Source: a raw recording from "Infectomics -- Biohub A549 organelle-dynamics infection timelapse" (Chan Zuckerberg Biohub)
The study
A collection of live A549 human lung adenocarcinoma cells carrying fluorescent organelle reporters, imaged in 3D over time on the Mantis label-free and light-sheet microscope, uninfected or infected with Zika or Dengue virus, to record organelle dynamics during infection.

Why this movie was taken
It is one of eight Zika fields (MOI 5, wells B2 and C2) filmed with this marker, alongside eight uninfected fields (wells B1 and B3); it was not chosen for what it shows and may be uneventful. Top panel: G3BP1 (green), a cytosolic protein that gathers in stress granules. Bottom panel: label-free phase of the same field, one plane. A viral sensor (magenta) is listed, but this well shows only background there, so no channel reports which cells are infected. 100 frames, 10 min apart, from 15 h to 31.5 h after infection (taking the archive's 'hours post perturbation' as the first frame); 0.189 µm per pixel. Fluorescence is a projection that may not span the whole cell depth, shown with gamma 0.7 and fixed contrast; the brightest parts can saturate. Bleaching, drift and focus are uncorrected. Fields of one well may overlap.

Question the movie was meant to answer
How, if at all, do G3BP1 distribution and cell appearance change over this period in a Zika-exposed culture?

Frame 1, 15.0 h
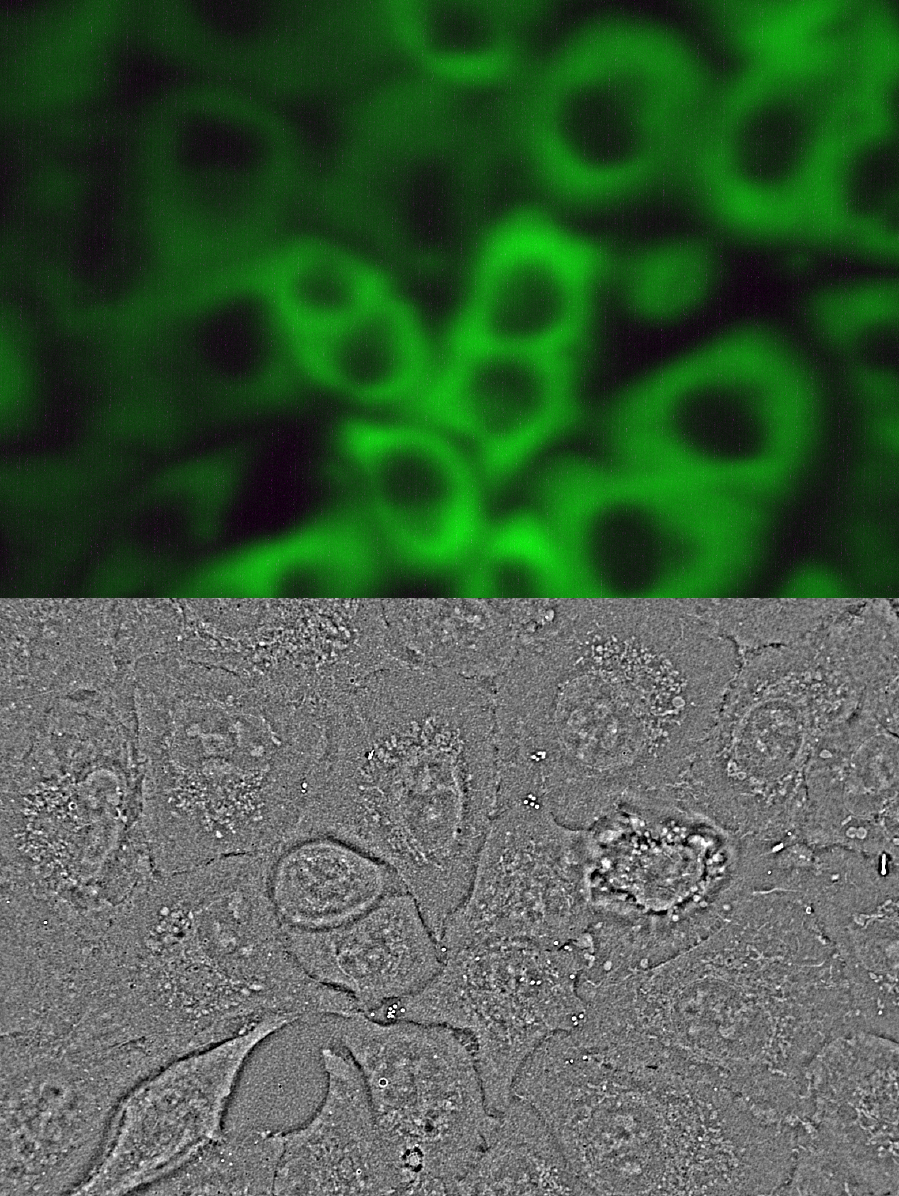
These are A549 lung epithelial cells in a nearly closed sheet, 15 h after exposure to Zika virus. In other work, G3BP1 is an RNA-binding protein that stays dispersed in the cytosol while ribosomes occupy mRNA. When stress kinases such as PKR, which senses double-stranded RNA, phosphorylate eIF2α and initiation stalls, exposed mRNA binds G3BP1 and condenses with it into stress granules. Zika replicates in remodelled ER membranes and is reported to blunt this assembly, partly by capturing G3BP1 (PMC6613768). The movie therefore asks whether G3BP1 condenses, stays dispersed or changes in level, and whether cells deteriorate.

At this point, G3BP1 is dispersed: it fills the cytoplasm smoothly and is largely excluded from nuclei, with no distinct granules, although small or faint ones could be lost in this blurred projection. Its level differs severalfold between neighbours, probably reflecting uneven reporter expression. Most cells are spread and look intact, with nucleoli and vesicles clustered beside the nucleus. One cell is contracted, with a coarse, blebbed surface, and its weaker G3BP1 signal shows no nuclear gap; it may be dividing or dying, and this blurred view cannot separate the two. Diffuse G3BP1 fits uninfected cells as well as infected ones with suppressed granules.

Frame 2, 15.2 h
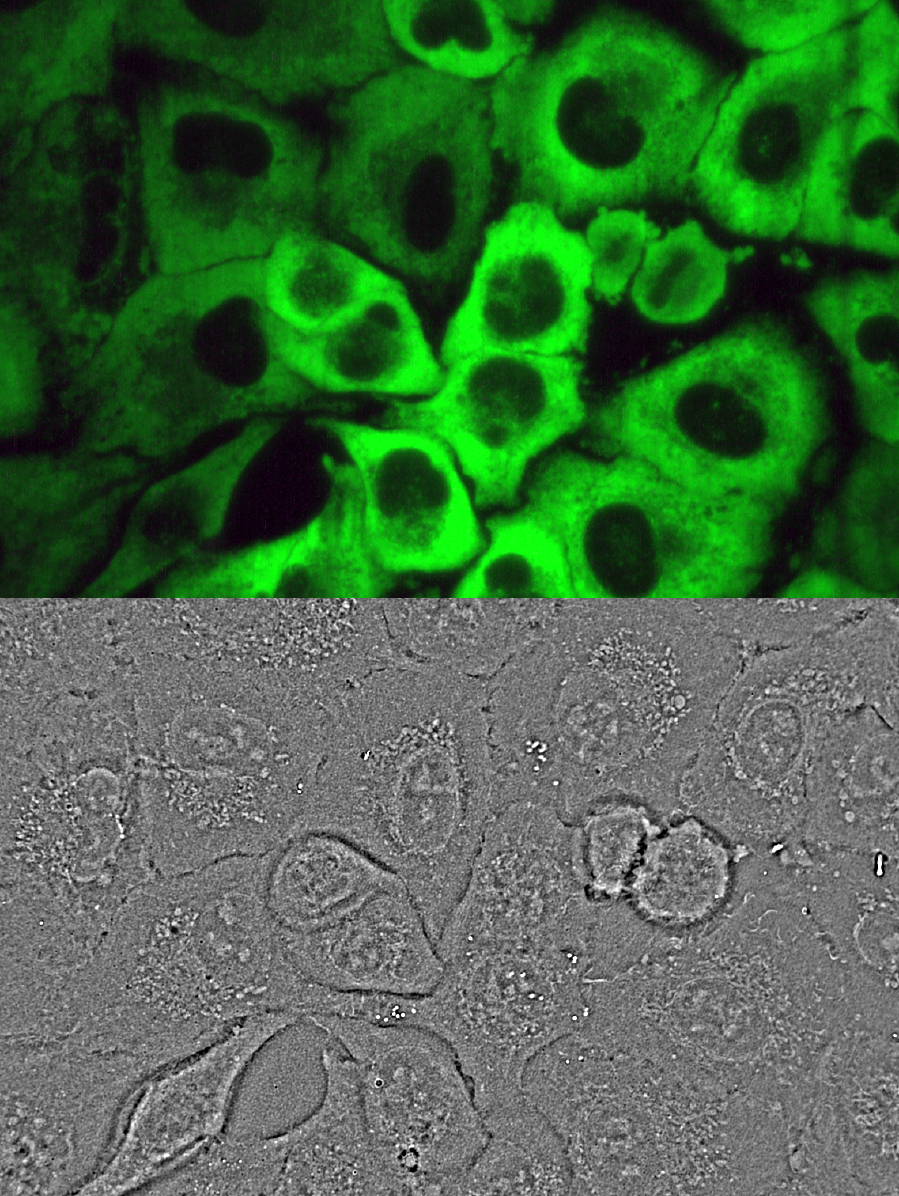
The contracted cell looks like one finishing division. It has resolved into two closely apposed, rounded bodies of unequal size with similar G3BP1 levels. The larger contains a bar-shaped G3BP1-poor zone, which would fit condensed chromosomes, and both have small surface blebs, which are common as the cortex contracts at cytokinesis. The blur at 15.0 h leaves open whether they separated in these 10 min; a mitotic cell beside an apoptotic fragment remains possible.

One weakly expressing cell near the left edge is already abnormal: angular G3BP1-free cavities hug its nucleus, and phase shows a sharp, wavy nuclear outline, so vacuoles probably surround the nucleus. Zika is reported to swell the ER into such vacuoles (PMC6971992), but nothing here marks infection.

In the rest of the sheet, G3BP1 remains cytosolic and excluded from nuclei. The sharper focus reveals only fine mottling, probably where organelles displace cytosol, and no large, discrete stress granules. The apparent rise in G3BP1 coincides with refocusing, so it is not evidence of accumulation. The neighbouring cells keep their shapes and contacts.

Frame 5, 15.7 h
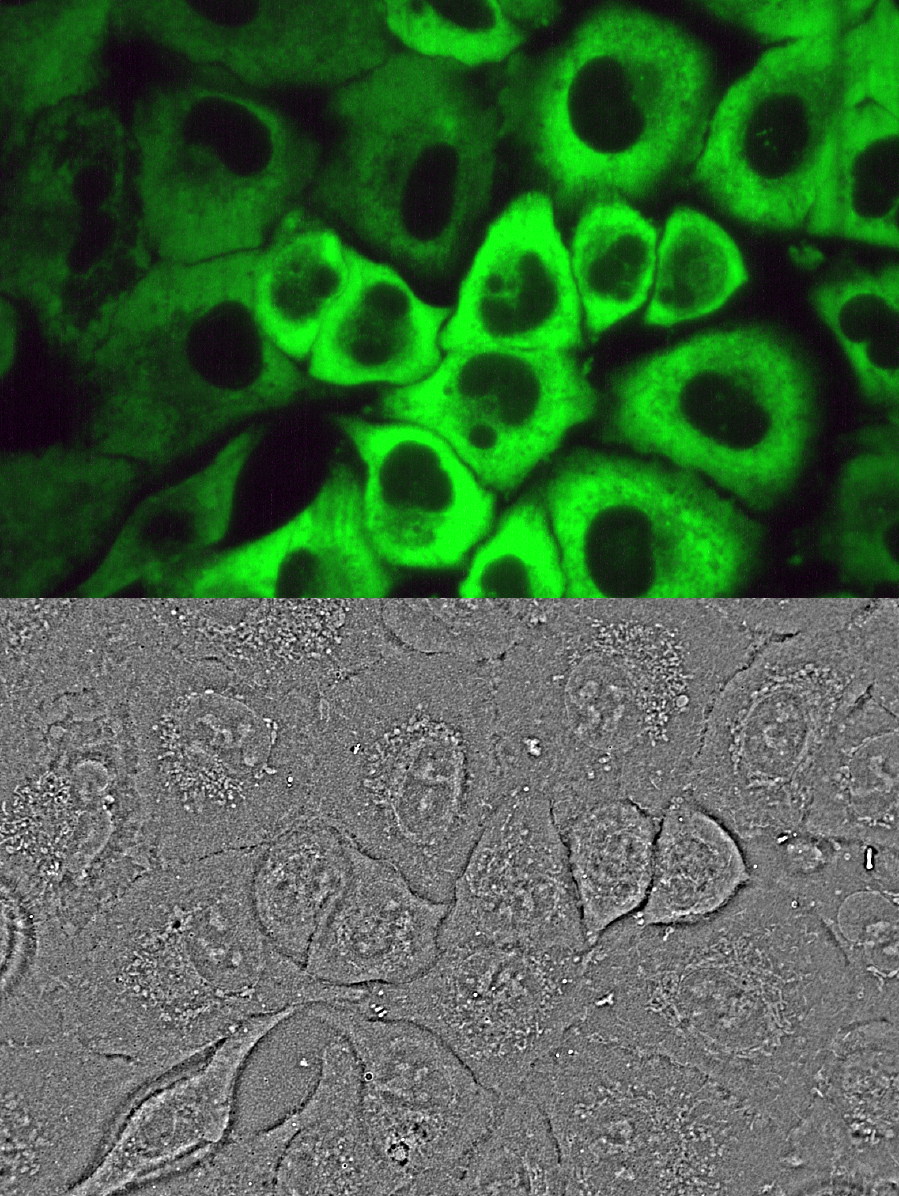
The paired bodies behave as daughters leaving mitosis, so the division reading now holds and apoptosis is unlikely. Over about 30 min they lose most of their surface blebs and flatten into angular cells of similar size. Rounded, G3BP1-poor zones emerge, clearer in one daughter than the other, as expected when nuclear envelopes re-form and chromatin decondenses. Their G3BP1 signal also brightens, probably because spreading brings more cytoplasm into the imaged depth; new synthesis need not be invoked. If this pair is infected, that has not blocked mitotic exit.

Nearby, a cell shows an increasingly distinct round G3BP1-free body beside its nucleus, either a micronucleus, a nuclear lobe or a vacuole. A cell at the field's edge has pulled in and rounded, leaving a gap; it may be entering mitosis or detaching.

Elsewhere G3BP1 stays finely mottled and cytosolic, with no clear stress granules, so there is still no sign of a granule response.

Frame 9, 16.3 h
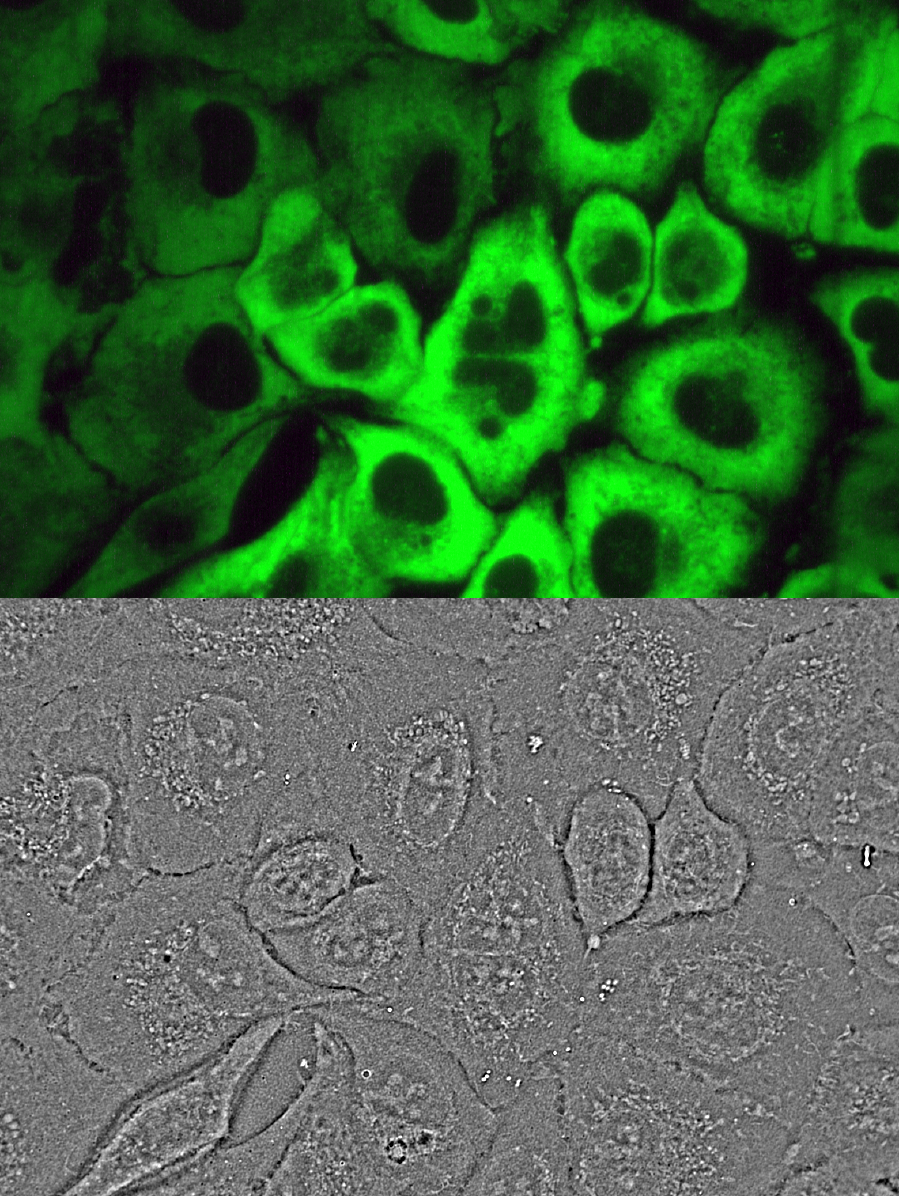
Two bright neighbouring cells in the middle of the sheet appear to have become one binucleate cell. At 15.7 h a border separated them, with slightly more G3BP1 in the upper one. By 16.0 h that border was gone, and G3BP1 now fills one continuous outline at a similar level, as expected if the cytosols mixed. The two nuclei have drawn close, leaving only a thin strip of cytoplasm between them.

Both nuclei are lobed and each has a persistent small G3BP1-poor body beside it, which favours micronuclei over a vacuole. These paired abnormalities suggest sister cells whose incomplete cytokinesis regressed, probably after faulty chromosome segregation. Their division was not seen, so fusion of separate cells remains possible, and neither route shows infection.

The recent daughters stay separate and well spread, though one also has a small round body beside its nucleus. The cell that rounded at the edge flattens again by 16.2 h and closes the gap; rounding on retraction fibres and re-spreading within about 40 min fits mitosis better than detachment, though its chromosomes lie outside the view. G3BP1 still forms no clear granules.

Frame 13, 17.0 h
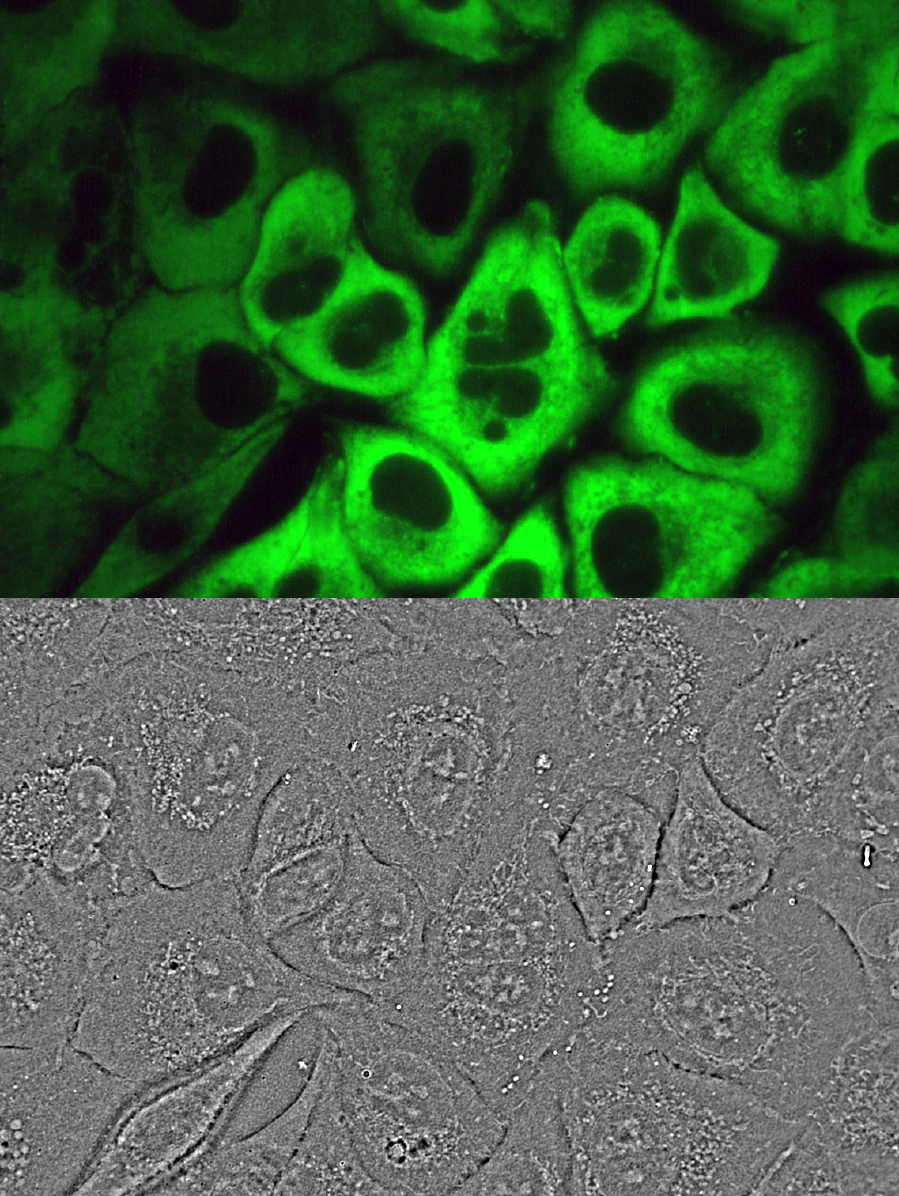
The binucleate cell is stable: its two nuclei stay pressed together and its cytoplasm shows no renewed border, so the merger was not a passing overlap or focus effect. The nuclei keep a roughly mirrored layout, each with its small G3BP1-poor body on the side away from its partner. This strengthens the case for sister nuclei from a failed division, although fusion is still not excluded.

The recently divided pair continues to re-enter interphase. One daughter is drawing out into an angular, spread shape, and a distinct round body now sits beside its nucleus. The other daughter's nucleus is folded or lobed, and its small surface projections come and go. Faulty chromosome segregation could explain these features, but without a DNA marker the round body could be a vacuole.

G3BP1 remains finely mottled in the cytosol, with no sustained granules. The darker nuclei probably reflect sharper focus rather than G3BP1 export. The left-edge cell still carries G3BP1-free cavities around its nucleus without shrinking, while its neighbours keep their contacts, so at 17 h the visible damage is confined to one cell and is not spreading.

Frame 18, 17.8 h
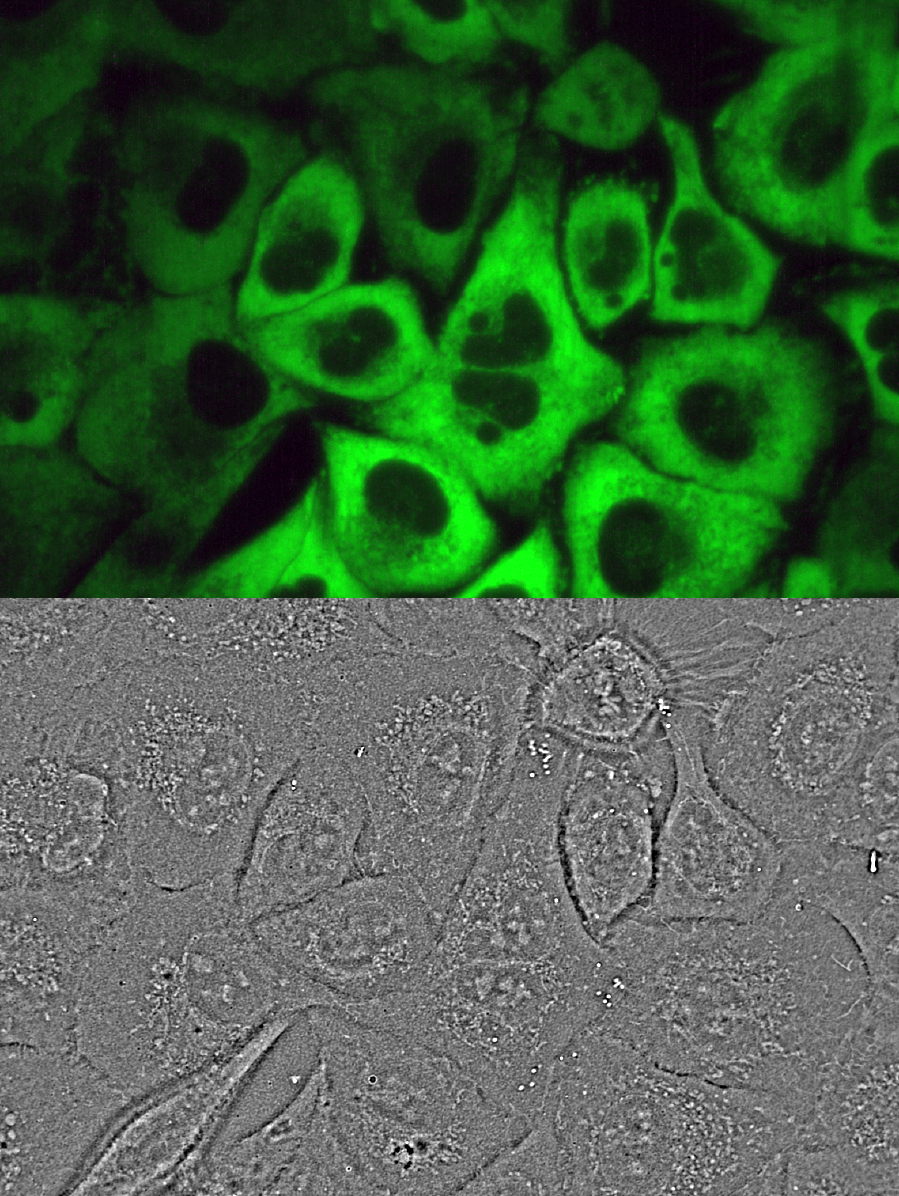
The cell above the recent daughters is entering mitosis. Its oval nucleus still excludes G3BP1 at 17.3 h. By 17.5 h that gap is lost while the cell remains spread, and by 17.7 h it has rounded up, leaving retraction fibres anchored to the substrate. This order fits nuclear envelope breakdown, which lets cytosolic G3BP1 flood the former nucleus, followed by cortical contraction and loosening of adhesions. Irregular G3BP1-poor patches and coarse central phase structure now probably mark condensed chromosomes, making detachment or death less likely. The weaker signal probably reflects mixing and a taller cell only partly sampled, rather than G3BP1 loss.

One recent daughter extends a process toward the vacated space. Its sister still forms small surface blebs, most numerous at 17.7 h and fewer now, and also has a round G3BP1-poor body beside its nucleus. The binucleate cell persists. Brief bright dots at cell margins look like surface protrusions, not stress granules, so G3BP1 still shows no granule response.

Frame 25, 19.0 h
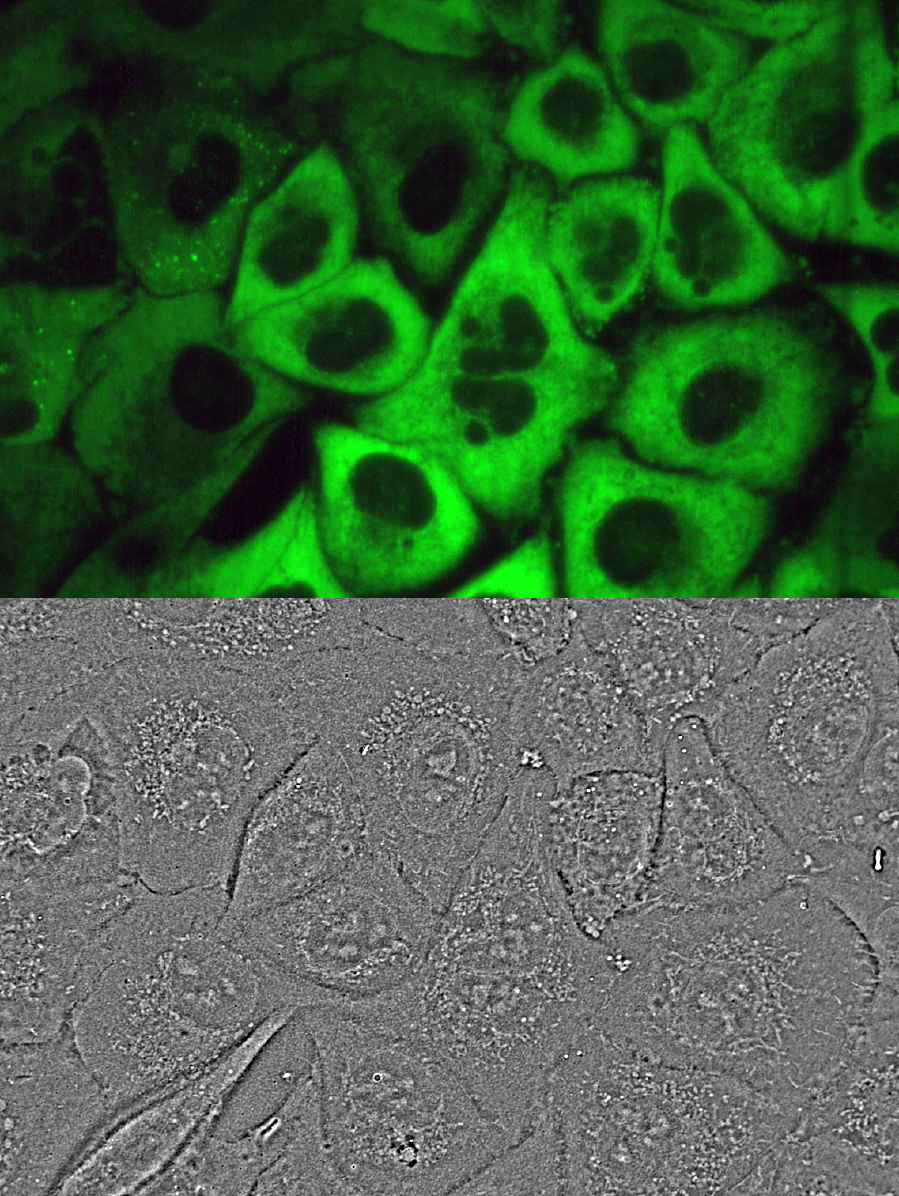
G3BP1 is now condensing into discrete granules in two weakly expressing cells, the first sustained departure from its dispersed state. Puncta appear in the cell at the left edge by 18.0 h and persist; its upper neighbour stays smooth until 18.7 h, then fills with many small cytoplasmic puncta by 18.8 h. At the same time a rounded G3BP1 patch appears beside its nucleus, inside the organelle-rich zone that had held little G3BP1. Persistence and cell-by-cell onset favour real granules over noise. Stalled initiation, for example through PKR sensing viral RNA, could free mRNA to form stress granules. RNase L could instead be responsible: in A549 cells given double-stranded RNA it produces small G3BP1 bodies without needing eIF2α phosphorylation (PMC7008361). Another stress would also fit, and infection is unmarked. The brightest cells remain diffuse, so high reporter expression is not what triggers it.

The mitotic reading is confirmed: the rounded cell shows a probable metaphase plate at 18.0 h, elongates by 18.2 h and is two blebbing daughters by 18.3 h. By 18.7 h both are spreading with G3BP1-excluding nuclei. The binucleate cell persists.

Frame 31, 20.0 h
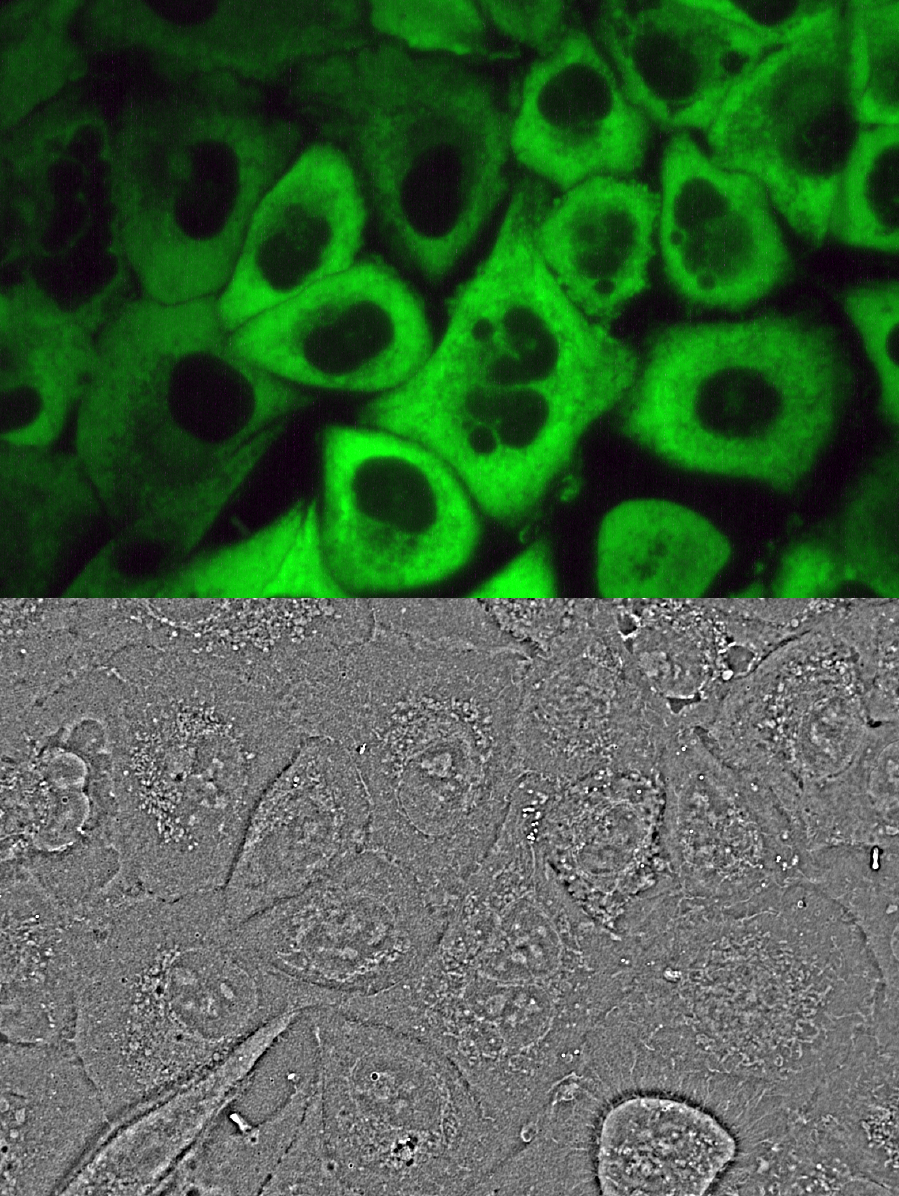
The G3BP1 granules have dissolved, so the condensation seen at 19 h was a reversible episode of about an hour in the upper cell. That cell still carries many puncta at 19.2 h, fewer at 19.3 h, a few faint ones at 19.5 h and none by 19.7 h; its left-edge neighbour also clears. The upper cell's small juxtanuclear G3BP1 patch outlasts them and is only fading by 20.0 h, so it is not simply one more granule. Both cells remain spread with smooth cytosolic G3BP1, fitting stress-granule disassembly as eIF2α is dephosphorylated, probably by GADD34–PP1, and mRNAs return to ribosomes. In other work, interferon-treated liver cells infected with hepatitis C virus cycle granules this way (PMC4996823), but a passing non-viral stress or viral suppression also fits. Nuclear outlines stay distinct, so defocus alone is unlikely.

Below the large oval cell, another cell probably enters mitosis. It is flat with a G3BP1-free nucleus at 19.8 h; by 20.0 h it has rounded up on retraction fibres and G3BP1 floods the former nucleus around a darker central patch, probably chromosomes. Division thus continues in this Zika-exposed sheet.

